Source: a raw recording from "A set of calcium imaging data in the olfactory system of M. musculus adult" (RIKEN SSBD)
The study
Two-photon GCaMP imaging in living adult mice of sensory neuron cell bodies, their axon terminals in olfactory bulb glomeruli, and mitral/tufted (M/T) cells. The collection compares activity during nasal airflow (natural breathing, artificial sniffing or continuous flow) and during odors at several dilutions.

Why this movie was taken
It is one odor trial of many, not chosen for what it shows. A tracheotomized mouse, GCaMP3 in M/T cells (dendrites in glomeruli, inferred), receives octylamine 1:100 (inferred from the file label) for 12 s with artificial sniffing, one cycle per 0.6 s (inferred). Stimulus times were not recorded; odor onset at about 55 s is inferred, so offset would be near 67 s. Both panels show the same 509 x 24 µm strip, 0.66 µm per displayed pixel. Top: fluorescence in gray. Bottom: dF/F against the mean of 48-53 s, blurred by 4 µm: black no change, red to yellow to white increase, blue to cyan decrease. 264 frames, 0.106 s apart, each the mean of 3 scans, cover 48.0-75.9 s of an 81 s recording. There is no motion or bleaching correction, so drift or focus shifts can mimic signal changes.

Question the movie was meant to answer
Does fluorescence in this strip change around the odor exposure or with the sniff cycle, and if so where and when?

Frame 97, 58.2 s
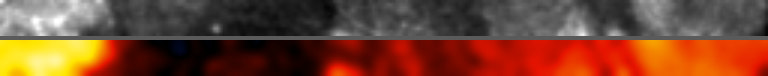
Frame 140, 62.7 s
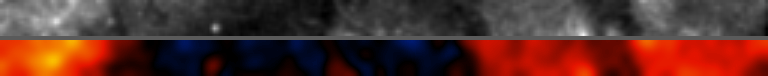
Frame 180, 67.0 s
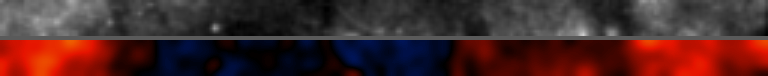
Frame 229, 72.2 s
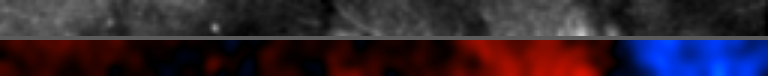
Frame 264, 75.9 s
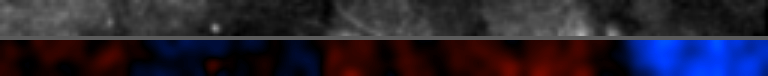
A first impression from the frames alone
A second transition near 70.4 s, 3 s after the inferred offset, may reveal an unrecorded change in airflow. Frames and notes: near 70.3-71.0 s the far-end residue ends fairly abruptly in the kymograph, fibre tufts sink toward baseline, and nearer tufts step up while nearly losing their swing. When that rhythm returns after 73 s its peaks fall about 0.2 s later in the cycle, in all four trials according to the notes. Inference: simultaneous changes of opposite sign and a repeatable phase reset suit a protocol event, such as sniffing paused or changed to steady flow and then restarted, better than separate recoveries. If so, the rhythm loss from 70.4 to 73 s is not adaptation, and the nearer glomerulus gains calcium when pulsed airflow stops. The outer silence before 70.4 s would still need a biological cause.

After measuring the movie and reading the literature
Sniff-linked rhythm returns later after odor ends
In four recordings of one spot in a mouse's smell-processing area, the sniff-linked calcium rhythm shrank several seconds after a smell ended and came back about 0.24 s later within each 0.6-s sniff, while a neighbouring spot kept its timing, so a long pause of the air pump is unlikely.

Missing first: there is no airflow log, no no-odor trial and no receptor-axon recording, so the cause is untested.

The first reader saw a transition about 3 s after octylamine ended and proposed that artificial sniffing had been paused near 70.4 s and restarted near 73 s. The four trials separate two things.

Seen in 4 of 4 trials: in one glomerulus-like territory (columns 490-595) the sniff-locked calcium rhythm shrinks after odor, is smallest around 71-72 s on average, and returns about 0.24 s later in the 0.6-s cycle (+0.20 to +0.25 s in 490-570). Mean calcium there rises meanwhile and peaks at 71.3-72.4 s.

Not seen: a shared event at 70.4 s. Average fitted steps lie within pre-odor fluctuation in every region, with mixed signs. The main trial does rise by 0.06-0.08 there, but the other trials do not agree.

A neighbouring territory (360-440) gives an internal clock. It has no coherent rhythm before odor but a small one after it. In 4 of 4 trials this exceeds the off-frequency controls in 67.9-70.4, 70.4-73 and 73-75.9 s, and its lag before and after the proposed pause differs by at most 0.03 s. Its best frequency is the pre-odor 1.67 Hz. A 2.6-s stop with a new starting phase should have removed and then moved it. In 1.3-s windows it is only marginal in single trials, so a pause of about 1 s on an unbroken clock remains possible.

On average the nearer rhythm behaves like two opposed components trading places: in non-overlapping windows its vector passes close to zero along one line. A crossfade beats the fixed pause in 4 of 4 trials, but an abrupt switch or a free pause does as well or better in some. 'Gradual' therefore describes the average, not each trial. The switch times differ, from 70.5 to 72.2 s.

The silent outer territory argues against a common optical oscillation; image shift and saturation are small. Smoothing, frame averaging and excerpting can change amplitudes but would not turn one territory and spare the next. Some light spread from the neighbour is possible.

Delayed inhibition, mixed cell populations, slow odor clearance or an altered airflow waveform are untested. The nearest paper opened, PMC7378796, reports phase shifts during odor in mitral cells. What may be new is the late, territory-specific shift after odor. The probable source paper could not be opened and may show it. The claim covers two territories, one field and one odor.

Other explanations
Pump stopped from 70.4 to 73 s and restarted with a new phase (first reader): about 3%; contradicted by the neighbour in 4 of 4 trials.
Brief pause (about 1 s) or reduced flow with the clock unbroken: about 8%; weak neighbour rhythm in half-windows allows it, but it cannot by itself produce the late return, because the neighbour's lag is the same before and after.
Slower pump: about 2%; neighbour at 1.67 Hz.
Changed airflow waveform at the same clock: about 10%; neighbour flips near 67 s, nearer territory over 70-75 s, so not a sole cause.
Abrupt switch of the nearer territory at a different time in each trial: about 30%; fits 2 of 4 trials as well or better than a crossfade.
Light or neuropil spread from the neighbour: about 10%; lags are close (+0.16, +0.24 s) and the strip between them (450-475) drifts from +0.15 to +0.29 s, but late amplitude in fluorescence units is about three times larger in the nearer territory (0.017 v 0.005, read from the plot).
Slow odor clearance in sensory input: about 30% as a contributor, untested.
Drift, focus or common optical oscillation: about 3%.
Figures overlap; they are not exclusive.

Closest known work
NEAREST OPENED: PMC7378796. Putative mitral cells shift sniff phase earlier during excitatory odor responses, attributed to inhibition overcome by odor drive; putative tufted cells keep theirs. Same: odor-dependent sniff phase in M/T cells. What is left as new: a late, near-opposite phase several seconds after odor in one glomerulus-like territory while its neighbour's phase is steady. I read passages and about 12,000 characters, not the whole paper.
PMC5179112 (passages opened): optogenetics and model; respiration-driven periglomerular inhibition shifts mitral phase. Differs: no post-odor course in the passages read.
PMC6397952 (passages opened): M/T cells reporting concentration decreases. Differs: spike count per sniff, not phase.
PMC4672005 (passages opened): responses change with concentration and adaptation (abstract).
PMC3761593 (not readable): title, from the reference in a check, names a persisting odor afterimage; possibly closest, unchecked.
PMC4585128 (not opened): habituation attributed to receptor neurons.
Iwata et al. 2017: not accessible.

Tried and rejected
Shared step at 70.4 s: none on average. Pause from 70.4 to 73 s with restart at a new phase: contradicted by the neighbour in 4 of 4 trials. Slower pump: not supported.
Went against my first version: per-trial fits do not choose between crossfade, abrupt switch and free pause; I had called the free pause worse in general, true pooled but false in 2 of 4 trials for 490-570. Neighbour rhythm is marginal in half-windows. The straight-line statistic was inflated by overlap. Adding a 0.1 step and refitting returns 0.1 more by construction, so it is no independent power test; the onset and 67.7 s steps are.
Other contrary or unused data: weak far-end rhythm, p 0.065 in 70.4-73 s; columns 130-200 already have a near-opposite lag (-0.23 s) before odor and -0.16 to -0.12 s after, so a near-opposite phase is not unique to the post-odor period. Outer territory cannot serve as a clock. A check was an empty test.
Processing: movies are compressed 8-bit excerpts, lightly smoothed, gamma 0.8 undone approximately, each frame the mean of 3 scans. This could alter amplitudes, and frame averaging damps them, but a fixed averaging cannot turn one territory's phase and not its neighbour's. The excerpt ends at 75.9 s, so full recovery was not seen. Windows and columns were chosen after seeing the data.

